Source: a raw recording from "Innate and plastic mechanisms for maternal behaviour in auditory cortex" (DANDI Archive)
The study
Virgin female mice can learn to retrieve isolated pups while co-housed with a mother and litter. The authors image calcium in excitatory or inhibitory auditory cortex neurons during pure tones, pup calls and calls morphed in tempo, asking how much call sensitivity is innate and how experience and oxytocin shape it.

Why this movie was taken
It is one of many recordings made to compare responses before and after co-housing. This C57BL/6 virgin was co-housed while slowed pup calls were played, tested for retrieval every 12 h, and imaged in vivo 24 h after she first retrieved. Calls with changed inter-syllable intervals were played; the session name suggests versions of prototypical calls 61f and 71b, but sound times are not stored. One grey panel shows two-photon imaging of a calcium indicator (not named) in excitatory neurons; a cell brightens as calcium rises with firing. The clip is an excerpt (raw frames 558-791 of 820), 232 frames at about 3.9 per second, 0 to 59.14 s. A 3-frame running mean (0.8 s) and slight spatial smoothing blur brief events. Contrast is fixed; motion and bleaching are not corrected. Scale is not recorded; the picture may be rotated or mirrored. The excerpt was not chosen for its content and may be uneventful.

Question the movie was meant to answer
Do excitatory neurons change in brightness while tempo-morphed pup calls are played, and if so, which cells and when?

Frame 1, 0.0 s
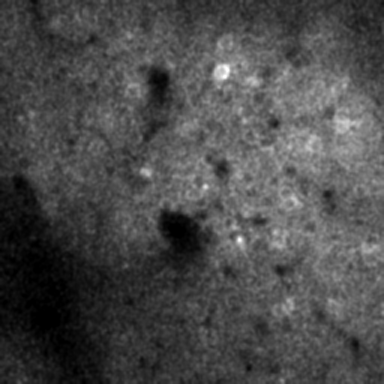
Excitatory neurons in the auditory cortex of this virgin mouse convert sound into spikes. Each burst opens voltage-gated calcium channels, and the indicator reports the calcium rise in the soma, usually outlasting the spikes because calcium and dye clear slowly. Thalamic and recurrent excitation drive these cells, while local inhibition limits which cells fire and how well they follow a train of syllables. The experiment probes whether neurons in a female that has just begun retrieving pups, after hearing slowed calls, respond to calls with altered inter-syllable intervals.

At this moment, most labelled somata stand only slightly above a diffuse glow, probably from neuropil: dendrites and axons carrying indicator. Several cells form faint rings, as expected when indicator fills cytoplasm and is largely excluded from the nucleus. One ring-shaped soma is far brighter than its neighbours; it could be firing, or simply hold more indicator or have high resting calcium, which one frame cannot separate. The small bright spots may be processes or cells cut at their edge. The unlabelled gaps are probably blood vessels, and the broad dark flank may be the shadow of a larger surface vessel. Sparse activity would be typical of this cortex, but no response can be claimed yet.

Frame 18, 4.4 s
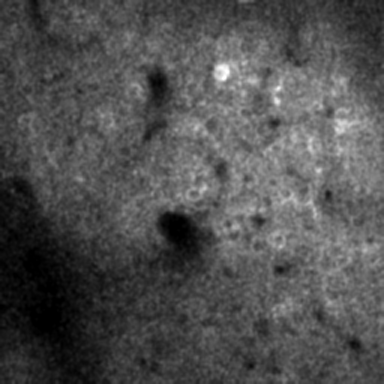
Individual neurons and stretches of neurite fire brief, separate calcium transients while most of the population stays near baseline. One ring-shaped soma on the right side of the field flares at 2.8 s and has nearly faded by 3.6 s, when a branched process, a compact spot and a thin straight process light up nearby. These dim by 4.4 s, as two small spots brighten farther away. The branched and straight segments are probably dendrites, where back-propagating spikes or local dendritic spikes open calcium channels. They could belong to one neuron crossing the plane repeatedly, or to several.

Two of the initial bright spots vanished within 0.8 s, so they were more likely transiently active neurites than static cell edges. The brightest soma hardly changes, favouring high indicator content or resting calcium over a burst. Slight focus shifts may sharpen some rings, but would not easily explain such isolated flares. Without sound times, spontaneous and call-driven activity cannot be separated.

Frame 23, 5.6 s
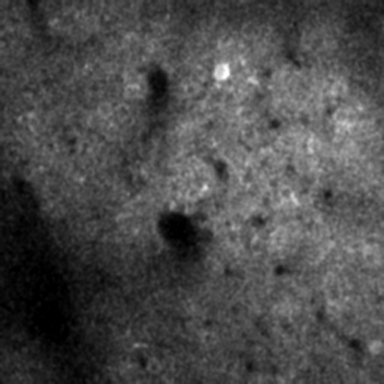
A few neurons and neurites begin separate transients while the diffuse neuropil glow rises briefly, by about 6% near 5.1 s, and falls just below its usual level by 5.6 s. Widespread weak calcium in axons and dendrites could cause such a swell, but a small movement or change in out-of-focus light could too, especially as the dim region near the shadowed flank rises most.

The clearest new activity is in a rounded soma near the lower right edge, which emerges from about 4.9 s and stays bright through 5.6 s, as expected if spiking keeps calcium entering its cytoplasm. The earlier pair of small spots has dimmed by 4.6–4.9 s, fitting a decaying neurite transient. A short oblique process near the lower border brightens at 5.1–5.4 s and is nearly gone by 5.6 s, perhaps a brief dendritic event, and a faint ring nearby appears at 5.1 s.

The field as a whole keeps the same pattern of cells and gaps, so a large slip in depth is unlikely; faint outlines that come and go here are mostly too noisy to interpret.

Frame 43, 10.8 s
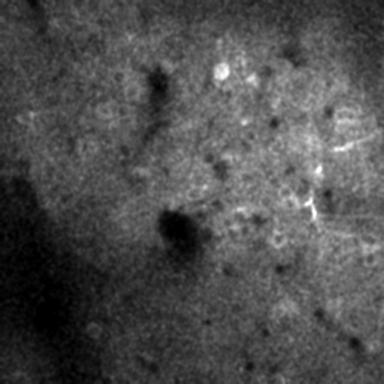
Excitatory neurons keep firing sparsely and mostly one at a time, until several neurites on the right side light up together. A soma beside the small central vessel glows at 6.1–6.9 s; another beyond the upper vessel, on its flank side, then flares at 6.9–7.4 s and fades by 7.9 s. A ring-shaped soma between the upper vessel and the brightest cell brightens weakly from 6.9 s, peaks around 8.2 s and fades, and a soma against the top of the upper vessel peaks at 10.0 s. A long thin process near the right edge shows at 9.0 s and fades by 10.0 s. The soma at the lower right edge behaves differently: it stays active throughout, brightest near 9.2 s, so it probably keeps spiking rather than firing one burst.

By 10.8 s a branched process, a compact spot above it and a straight process flare within about 0.8 s, the same trio as at 3.6 s. A fainter process toward the small central vessel rises with them both times. This repeat favours one neuron's dendrites crossing the plane, or neurites driven by shared input, with calcium probably entering during back-propagating or dendritic spikes. Whether a call triggered this remains unknown.

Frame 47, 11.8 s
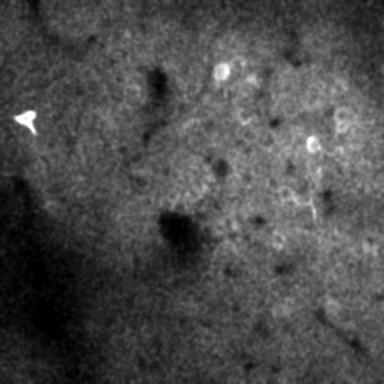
A neuron near the shadowed flank opposite the neurite trio probably fires a strong burst, letting calcium flood its soma and the bases of its processes. It is only a faint outline at 10.8 s, shows a clear cytoplasmic ring around a dark nucleus by 11.0 s, and is intensely bright from 11.3 to 11.8 s. Its pointed soma and tapering extensions suit a pyramidal cell; the nucleus may seem to fill only because the display saturates. Averaging blurs the onset, but such a large, sustained rise in one cell is hard to explain by focus.

On the other side, a ring-shaped soma between the straight process and compact spot brightens from 11.0 s, peaks around 11.5 s and stays bright, while the trio fades, the straight process first. This soma was silent when the trio rose and brightens only as it decays, which argues against back-propagation from this soma into the trio. The two somata's near-coincident onset could reflect shared input, call-driven or spontaneous, or chance.

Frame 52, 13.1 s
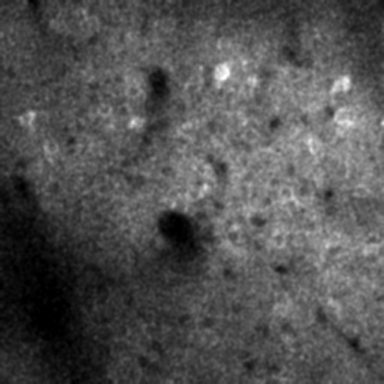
The burst in the pyramidal neuron by the shadowed flank has ended, and pumps and exchangers are probably clearing its calcium while the indicator unbinds. Its soma and processes dim steadily from 11.8 s to a faint outline at 13.1 s. Because the cell keeps its shape as it fades, decay is a better explanation than loss of focus. A dimmer centre emerges by 12.0 s, supporting the idea that display saturation hid the nucleus. The ring-shaped soma across the field dims in parallel, and the straight process is gone by 12.8 s.

Activity then passes to other cells: a soma near the right edge brightens from 12.3 s, peaks around 12.8 s and stays bright, while a compact profile beside the upper vessel flares only at 13.1 s. The diffuse neuropil glow is still ordinary at 12.8 s and then rises by about 6% at 13.1 s. Weak, widespread axonal and dendritic calcium would do this, as would a small brain movement or more out-of-focus light, so it cannot yet be called a population response. A shared call-driven input remains unproven.

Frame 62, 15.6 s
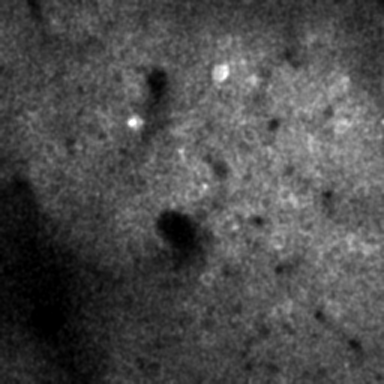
One neuron, or a thick process, beside the lower end of the upper vessel probably fires two separate bursts, each reopening its calcium channels. Its compact profile is moderately bright at 13.1 s, peaks near 13.6 s, falls to about a third of that by 14.3–14.6 s, then rebounds at 15.1 s and is very bright by 15.4–15.6 s. The rest of the field keeps its pattern through the dip, so calcium clearance and renewed firing are much likelier than a change of focus.

The first burst coincides with the crest of a brief field-wide swell of neuropil glow, about 9% at 13.3 s, and with a faint ring-shaped soma by the shadowed flank that shows at 13.1–13.6 s. The second burst has no such accompaniment, so this unit does not need widespread activity in order to fire.

Most of the earlier activity subsides: the pyramidal cell by the shadowed flank sinks into background, and the two somata near the right edge dim unevenly. A small ring below the large central vessel appears at 15.1 s and could be weakly active. The bursts' spacing of about 2 s might follow repeated sounds, but equally spontaneous firing.

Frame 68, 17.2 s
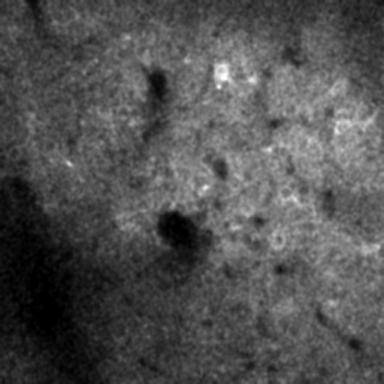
The twice-active neuron, or thick process, beside the upper vessel stops firing, and its calcium is probably being pumped out or sequestered. It is dimming by 15.9 s, falls to about half by 16.4 s and is a weak remnant by 16.9–17.2 s. This smooth decline over about 1.5 s in one unchanged place fits clearance, with the 0.8-s averaging stretching it slightly.

The small ring below the large central vessel also fades early. The crisp ring right of that vessel is a steadily visible cell whose brightness hardly changes, so it need not be firing.

Near the right edge, a soma and an adjoining process grow brighter from 16.6 s, a small spot appears by the shadowed flank at 16.9–17.2 s, and a faint cell beside the large vessel, on the flank side, begins to rise at 17.2 s. The neuropil glow climbs with them, by about 5% at 17.2 s. This could mean weak input spreading across many cells, but the same swell could come from movement or out-of-focus light, so none is a secure call response.

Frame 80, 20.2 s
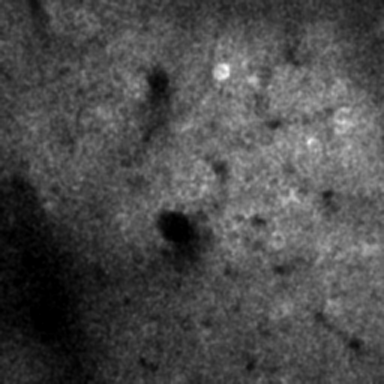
Excitatory neurons keep firing in a scattered sequence rather than as one synchronous population. A cell beside the large central vessel, on the flank side, forms a weak ring that peaks around 17.7 s. A soma near the upper right margin probably fires a short burst: its cytoplasmic ring emerges by 17.7 s, peaks around 18.2 s and is nearly gone by 19.2 s. The nearby brightest soma changes little, so focus alone is an unlikely cause. As that burst fades, a compact oblique profile just below the brightest soma flares at 18.7 s, dims by 19.7 s and disappears; it is probably a dendritic segment, although a clipped soma is possible.

A soma well beyond the upper vessel, on its flank side, glows from 18.7 to 19.7 s, while a ring near the small central vessel stands out at 18.2–18.9 s. A process near the lower right edge brightens at 18.9–19.7 s, and a ring-shaped soma toward the right edge brightens around 19.7 s, then weakens. The staggered onsets do not suggest one shared response, but differing call-evoked latencies or spontaneous firing both remain possible.

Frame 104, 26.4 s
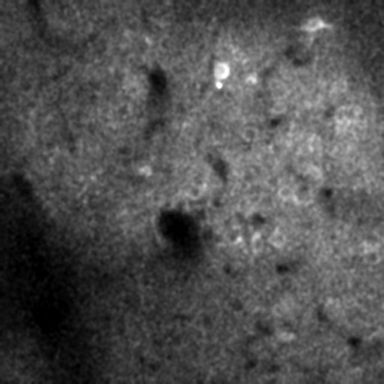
A linked set of dendrite-like processes fires twice in about 3 s, probably as back-propagating or dendritic spikes let calcium into many branches together. The familiar trio is bright at 21.2 s, weak at 22.3 s, brightest at 24.1–24.3 s and nearly gone by 25.3 s. A fainter process toward the small vessel, on the trio's far side from the straight process, rises and falls with it. This repeated co-activation strengthens the case for one branching neuron, though shared input could also do it. The spacing of its flares (about 7, 10 and 3 s) shows no fixed rhythm, but without sound times a call response stays possible.

Other cells fire separately: a soma with fine processes near the lower right edge at 23.3 s, then a ring-shaped soma right of the large vessel, very bright at 25.3 s and dim by 26.4 s. By then, a soma or process with tapering extensions at the upper right margin, a compact spot under the brightest soma and a profile between the upper and large vessels have lit up. The tissue slides slightly between 25 and 26.4 s and the imaged plane probably drifts with it, so newly sharp faint rings may only reflect focus, and the trio's loss may be partly that too.

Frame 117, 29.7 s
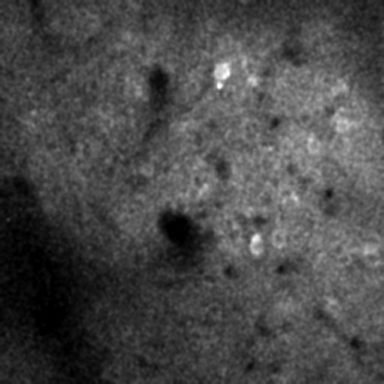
A neuron just right of the large central vessel probably fires a strong burst, flooding its cytoplasm with calcium. Its soma is faint at 26.9 s, forms a bright ring around a darker nucleus by 27.4 s and saturates the display by 27.9–28.2 s. It dims gradually through 29.7 s, when the nucleus shows again, as expected while calcium is cleared. Nearby somata barely change, so this is one cell's firing rather than a shared response. It lies exactly where a soma was bright at 25.3 s, so this is a second burst of the same neuron about 3 s later, but without sound times neither can be tied to calls.

The cell at the upper right margin loses its tapering extensions after 26.9 s and becomes a large faint ring at 27.4 s, so calcium decay and a small move to another depth probably combine. The compact profile between the upper and large vessels is brightest at 26.9 s and fades by 27.9 s, a modest transient. The spot under the brightest soma vanishes at 27.9 s and is bright again by 28.4–28.7 s; it may be a dendrite firing repeatedly, or a process grazing the drifting plane.

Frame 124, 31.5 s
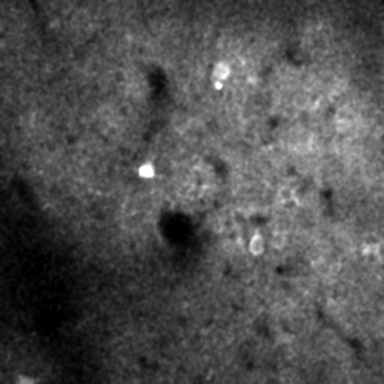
A cell body or thick process between the lower end of the upper vessel and the large central vessel probably fires a strong burst, opening calcium channels faster than its pumps can clear the calcium. Its compact profile is near background at 29.7–30.0 s, brightens at 30.2 s, is intense by 30.5 s and saturates the display through 31.5 s. It sits where a modest transient occurred at 26.9 s, so it is probably the same unit firing harder. The neighbouring field changes far less, so focus alone is unlikely. The sustained plateau suggests continued spiking or slow clearance, which saturation prevents us from separating.

The neuron right of the large vessel keeps dimming and is nearly lost at 30.7–31.0 s, then returns as a crisp ring at 31.5 s. The steady ring beside it does not sharpen in the same way, so renewed firing is likelier than a return of focus.

At the field's lower margin beside the shadow, a profile cut by the border brightens from 30.5 s and stays bright, probably another active cell. Thin oblique neurites in the lower field also appear at 30.7 s and fade, so they may be brief transients or only newly in focus.

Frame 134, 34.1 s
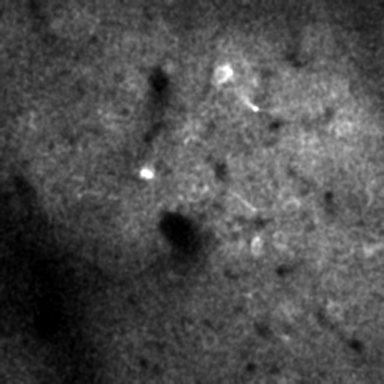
The neuron right of the large central vessel fires again, and strongly, reopening its calcium channels. Its cytoplasmic ring at 31.5 s gives way to a saturated soma by 32.0 s, which holds through 33.0 s, dims with the nucleus re-emerging at 33.5 s and is faint by 34.1 s. The crisp ring at 31.5 s was thus the onset of this burst. Bursts at 25.3, 28.2 and 32.0–33.0 s show repeated activation of one cell, but without sound times they cannot be matched to calls.

This burst does not stand alone. At 32.0 s the neuropil glow rises by about 7% over the whole field, and short neurite segments and spots light up on both sides of it, fading by 32.8 s. That is what weak input shared by many cells would look like, although movement or out-of-focus light could also lift the background. Meanwhile the structure between the vessels slowly clears calcium, though it remains bright.

From 33.0–33.3 s a process below the brightest soma appears, and a thin straight neurite follows by 33.5–34.1 s. The tissue slides slightly at just this time and the brightest soma blurs and broadens, so both may simply have entered the plane.

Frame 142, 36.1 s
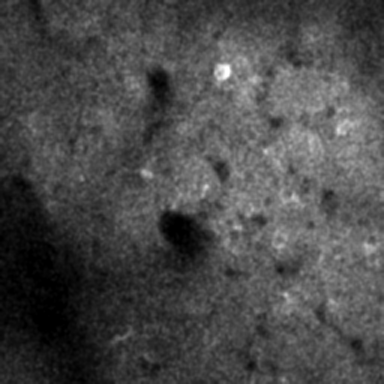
Calcium now falls in the structure between the upper and large central vessels, probably because its firing has stopped and pumps are removing the ion. It stays bright through 34.3 s, shrinks and dims slightly by 35.1–35.3 s, then drops to a faint remnant by 36.1 s. No dark nucleus emerges as it fades, so a thick process or clipped cell edge remains as likely as a small soma. The neuron right of the large vessel also sinks toward background by 34.8 s, and the thin straight neurite disappears with it.

The process below the brightest soma persists until 35.1 s, weakens at 35.3 s and is gone by 35.8–36.1 s. Its loss follows the tissue's return from its displaced position, and the brightest soma regains a crisp ring with a dark nucleus as it goes. The process therefore probably left the plane rather than lost its calcium. A short wavy neurite near the shadowed flank's lower end appears at 35.3 s and persists faintly, either weakly active or crossing focus. No population-wide response is apparent.

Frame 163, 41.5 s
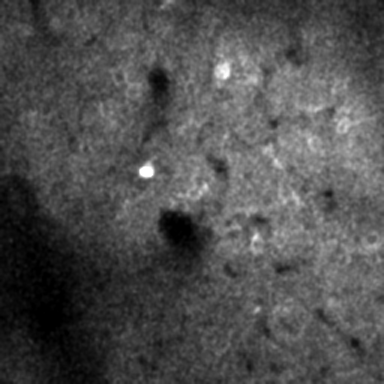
The structure between the upper and large central vessels fires repeatedly, probably in three bursts that each reopen its calcium channels before the previous load has cleared. From its faint remnant it recovers to a modest peak at 37.1 s, sags by 38.7 s, saturates the display at 38.9–39.7 s, dims at 40.5 s and is brightest again at 40.7–41.5 s. The vessels beside it change little during these dips, so focus alone is an unlikely cause. A thin process now extends from it, which suits a small soma or a thick dendrite giving off a branch. It lies well below the profile beside the upper vessel that burst twice near 13–16 s, so it is a different unit, or at least a different part of a cell.

At 40.5 s a chain of oblique neurite segments on the right flares, weakens, and brightens again near 41.5 s. It runs closer to the field's centre than the recurring trio, which stays at baseline, so this is another dendrite, or the dendrite of another neuron. At 41.5 s the upper rim of the neuron right of the large vessel also brightens, a much weaker transient than its earlier bursts. Several neurites near the lower border flicker at 37.9–38.7 s.

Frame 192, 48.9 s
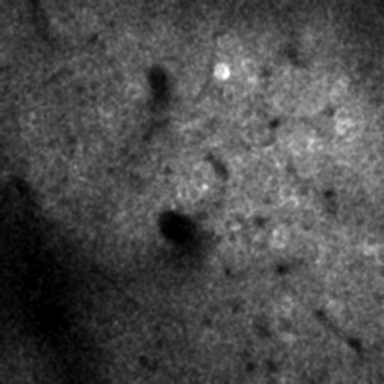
The population moves into a quieter stretch as the strongly active structure between the upper and large vessels stops firing and clears its calcium. It saturates the display at 41.5 s, is much dimmer by 42.8 s, only a smudge at 44.0 s and lost by 45.1 s, a steady decline in place that clearance explains better than focus. The oblique neurites on the right and the weak rim transient of the neuron right of the large vessel also fade by 42.8–44.0 s.

What follows is weaker. A soma beside the upper vessel, on its flank side, glows from 44.0 s, peaks around 44.5 s and dims by 46.3 s. The pyramidal neuron by the shadowed flank then fires again: its soma and the bases of its processes reappear at 45.6–46.1 s, about a quarter as bright above background as in its burst at 11.3–11.8 s, so it probably fires fewer spikes this time. A curved process in the lower right shows mainly at 47.6 s and a small spot on the right at 47.9 s; both may be modest transients. A compact spot beside the small central vessel comes and goes. No coordinated response appears, although brief transients could be missed.

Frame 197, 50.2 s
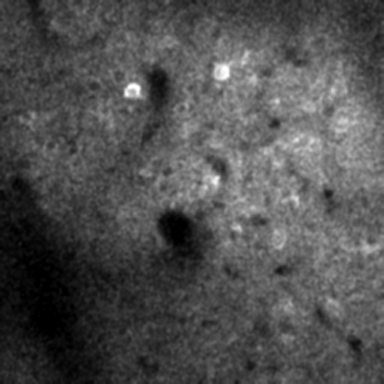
The quiet stretch ends for one neuron beside the upper vessel, on its flank side, which probably fires a burst that lets calcium flood its cytoplasm. Its soma is barely visible through 49.2 s, forms a pale ring by 49.4 s, is bright by 49.7 s and still climbing at 50.2 s. The nucleus stays darker, and the rim is brightest on one side, perhaps because the plane cuts the cell off-centre. The adjacent vessel and the brightest soma change little during the rise, so focus alone is an unlikely cause. It is the cell that glowed more weakly at 44–45 s, not the one farther from the vessel that glowed near 19 s; it is now about twice as bright above background, though still not demonstrably call-driven.

A tiny spot on the right brightens at 49.2–49.7 s and fades. It lies on the oblique neurite that flared at 40.5 s, so that dendrite is probably active again. The compact spot beside the small central vessel disappears, and a broader patch against that vessel grows from 49.4 s to become bright by 50.2 s, a localised rise that fits calcium entry into a process or clipped soma.

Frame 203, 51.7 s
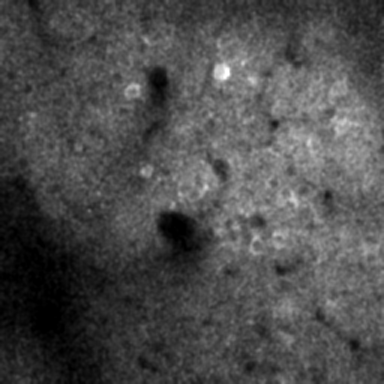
The neuron beside the upper vessel stops firing strongly, and its pumps and exchangers probably clear the calcium from its cytoplasm. Its soma is brightest around 50.7 s, dims from 50.9 s and is a modest ring around a darker nucleus by 51.7 s. Because the cell keeps its outline as it fades, clearance explains this better than loss of focus.

The patch against the small central vessel peaks around 50.4–50.7 s and then fades, leaving only a weak remnant by 51.5 s. The field shows no matching change of plane, so this too is probably a calcium transient running down.

Two familiar units then reappear faintly. The neuron right of the large vessel, active earlier near 25–33 s, shows an open ring by 51.5–51.7 s that is still brightening. A small ring also shows where the repeatedly active structure lies between the upper and large vessels, which favours a small soma after all. Both are far weaker than in their bursts, so a few spikes are possible, as is a slight change of depth. No shared response is evident.

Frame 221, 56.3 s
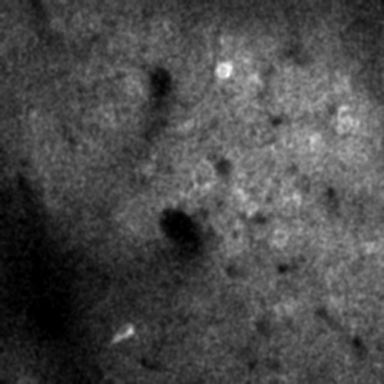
A cell or thick dendrite at the lower end of the shadowed flank becomes bright, either because it fires a sustained burst or because tissue movement brings it into the plane. Its wedge-shaped, tapering profile is barely present at 53.3 s, faint at 54.0 s and bright from 54.8 through 56.3 s. The tissue slides sideways from about 53.5 s and stays displaced through 56.3 s, so firing and focus cannot be separated here. The wavy neurite seen nearby at 35–36 s, after the earlier slide, may belong to the same cell.

The patch against the small central vessel flares again at 52.5 s and dims by 53.3 s, before the slide, so it is better evidence of a second transient. At 54.0–54.8 s a spot with a fine tail below the brightest soma and an oblique process beyond the small vessel brighten together and then weaken. Both lie where a process and a thin neurite appeared during the slide at 33–35 s, so the plane has probably revisited the same depth, although the thicker oblique process is much brighter this time.

The neuron beside the upper vessel finishes clearing its calcium. A ring near the right edge sharpens by 55.6–56.3 s, perhaps only from focus. No call response can be assigned.

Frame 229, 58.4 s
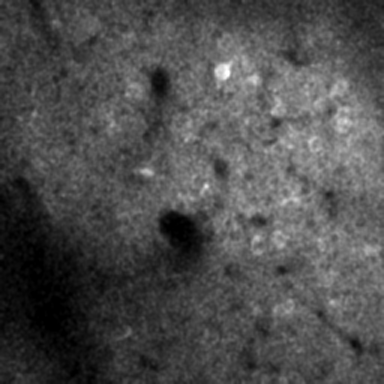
The wedge-shaped cell or thick dendrite at the lower end of the shadowed flank fades, by calcium clearance after firing or by leaving the plane. Its profile is bright at 56.6 s, clearly dimmer by 57.1 s, then shrinks to a thin curved remnant by 58.4 s. The tissue slides back over the same interval, so its fade, like its appearance, is not secure evidence of firing. Rings that sharpen near the right edge at this time need not be active either.

Other neurons probably fire weakly. The neuron right of the large vessel forms a ring from 57.6 s, is brightest at 58.1 s and remains visible at 58.4 s, while the ring beside it stays visible throughout, making focus alone less likely; this is far weaker than its bursts near 25–33 s. The repeatedly active structure between the upper and large vessels also strengthens from 57.6 s and peaks at 58.1–58.4 s as a short process-like profile, and a small neurite near the small central vessel is clearest at 58.1 s. Their overlap could reflect shared input, the returning plane or chance; no call response can be assigned.

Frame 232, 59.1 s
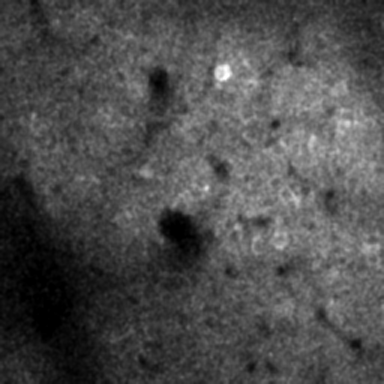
No neuron clearly starts a new burst here. Several rings near the right edge soften together at 58.6–58.9 s, while a forked neurite sharpens beside them; the plane may slip slightly in depth, so the fading rings need not mean falling calcium and the neurite need not be firing.

The profile between the upper and large vessels dims from 58.4 s to a dull patch at 59.1 s, and the curved remnant by the shadowed flank almost disappears. Calcium clearance after firing is plausible for the first; the second has been confounded by tissue movement. Of the paired somata right of the large vessel, one weakens only slightly, to an open arc, while its neighbour stays a clear ring. The brightest soma remains as bright as at the start, which fits high indicator content better than a passing burst.

The clip thus ends as it ran: sparse, staggered activity, with individual cells bursting repeatedly but no response assignable to calls without sound times.

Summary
Auditory cortex excitatory neurons integrate thalamic and recurrent input, with inhibition limiting which cells fire. Spikes open voltage-gated calcium channels; calcium and indicator clear slowly, so brief bursts leave longer transients.

Here activity was sparse and staggered. Dendrite-like processes on one side flared together near 3.6, 10.8, 21.2 and 24.1 s; a separate oblique dendrite flared at 40.5 and 49.4 s. A pyramidal-shaped neuron by the shadowed flank burst at 11.3–11.8 s and fired weakly again at 45.8 s. A profile beside the upper vessel burst at 13.6 and 15.5 s. A neuron right of the large vessel burst at 25.3, 28.2 and 32.0–33.0 s, with weaker transients near 41.5, 52 and 58.1 s. A structure between the vessels was active at 26.9, 30.5–35, 37.1 and 38.9–42 s. A neuron beside the upper vessel glowed at 44.5 s and burst at 49.7–50.9 s. A profile at the flank's lower end was bright at 54.8–56.6 s, while the tissue was displaced.

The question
This movie answers partly. Individual excitatory neurons do brighten; the clearest are the pyramidal-shaped cell (11.3–11.8 s), the neuron right of the large vessel (25.3, 28.2 and 32.0–33.0 s), the structure between the vessels (30.5–35 and 38.9–42 s), and the neuron beside the upper vessel (49.7–50.9 s). Most faded while keeping their outlines, favouring calcium clearance over focus loss.

It does not show whether calls caused this. Sound times are missing and repeats follow no fixed rhythm. The field-wide glow swells briefly, most at 13.3 s (9%) and 32.0 s (7%), without significant periodicity. A recording of the same mouse during pure tones fluctuates as much, so the swells are not evidence of call responses. Small tissue slides, at about 25–26.6, 33–35 and 53.5–58 s, make new or lost neurites then unreliable, and averaging hides syllable-scale timing. Effects of co-housing cannot be judged from this clip alone.

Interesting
1. Separate processes flared together four times in 24 s, rising and falling almost in proportion. They may be one neuron's dendrites carrying back-propagating or dendritic spikes, or several neurites sharing input. I am confident that the co-activation is real, less so of one tree. It was not seen after the slide near 25 s, which may have moved it out of plane. Volumetric imaging with sparse labelling, or filling one cell, would test this.

2. A few cells burst repeatedly while most stayed near baseline. In mice trained to associate a sound with reward, about 5% of layer 2/3 auditory cortex neurons reliably burst to that sound [PMC7459331], so a small call-preferring subset is conceivable; recurrent spontaneous firing is equally so. The repeats are secure for the neuron right of the large vessel; preference is speculation. Motion-corrected traces aligned to sounds, with silent trials and many repeats, would separate these.

3. The brightest soma stayed bright throughout, its overall brightness varying by only 2–3%, though the display clips its brightest parts. High indicator content is likeliest; high resting calcium, tonic firing or poor health is possible. If the indicator is a GCaMP, strong long-term expression can fill the nucleus and blunt responses [PMC9699699], which the often disc-like profile would fit. Imaging across days, a calcium-insensitive co-expressed marker and targeted recording would distinguish them.

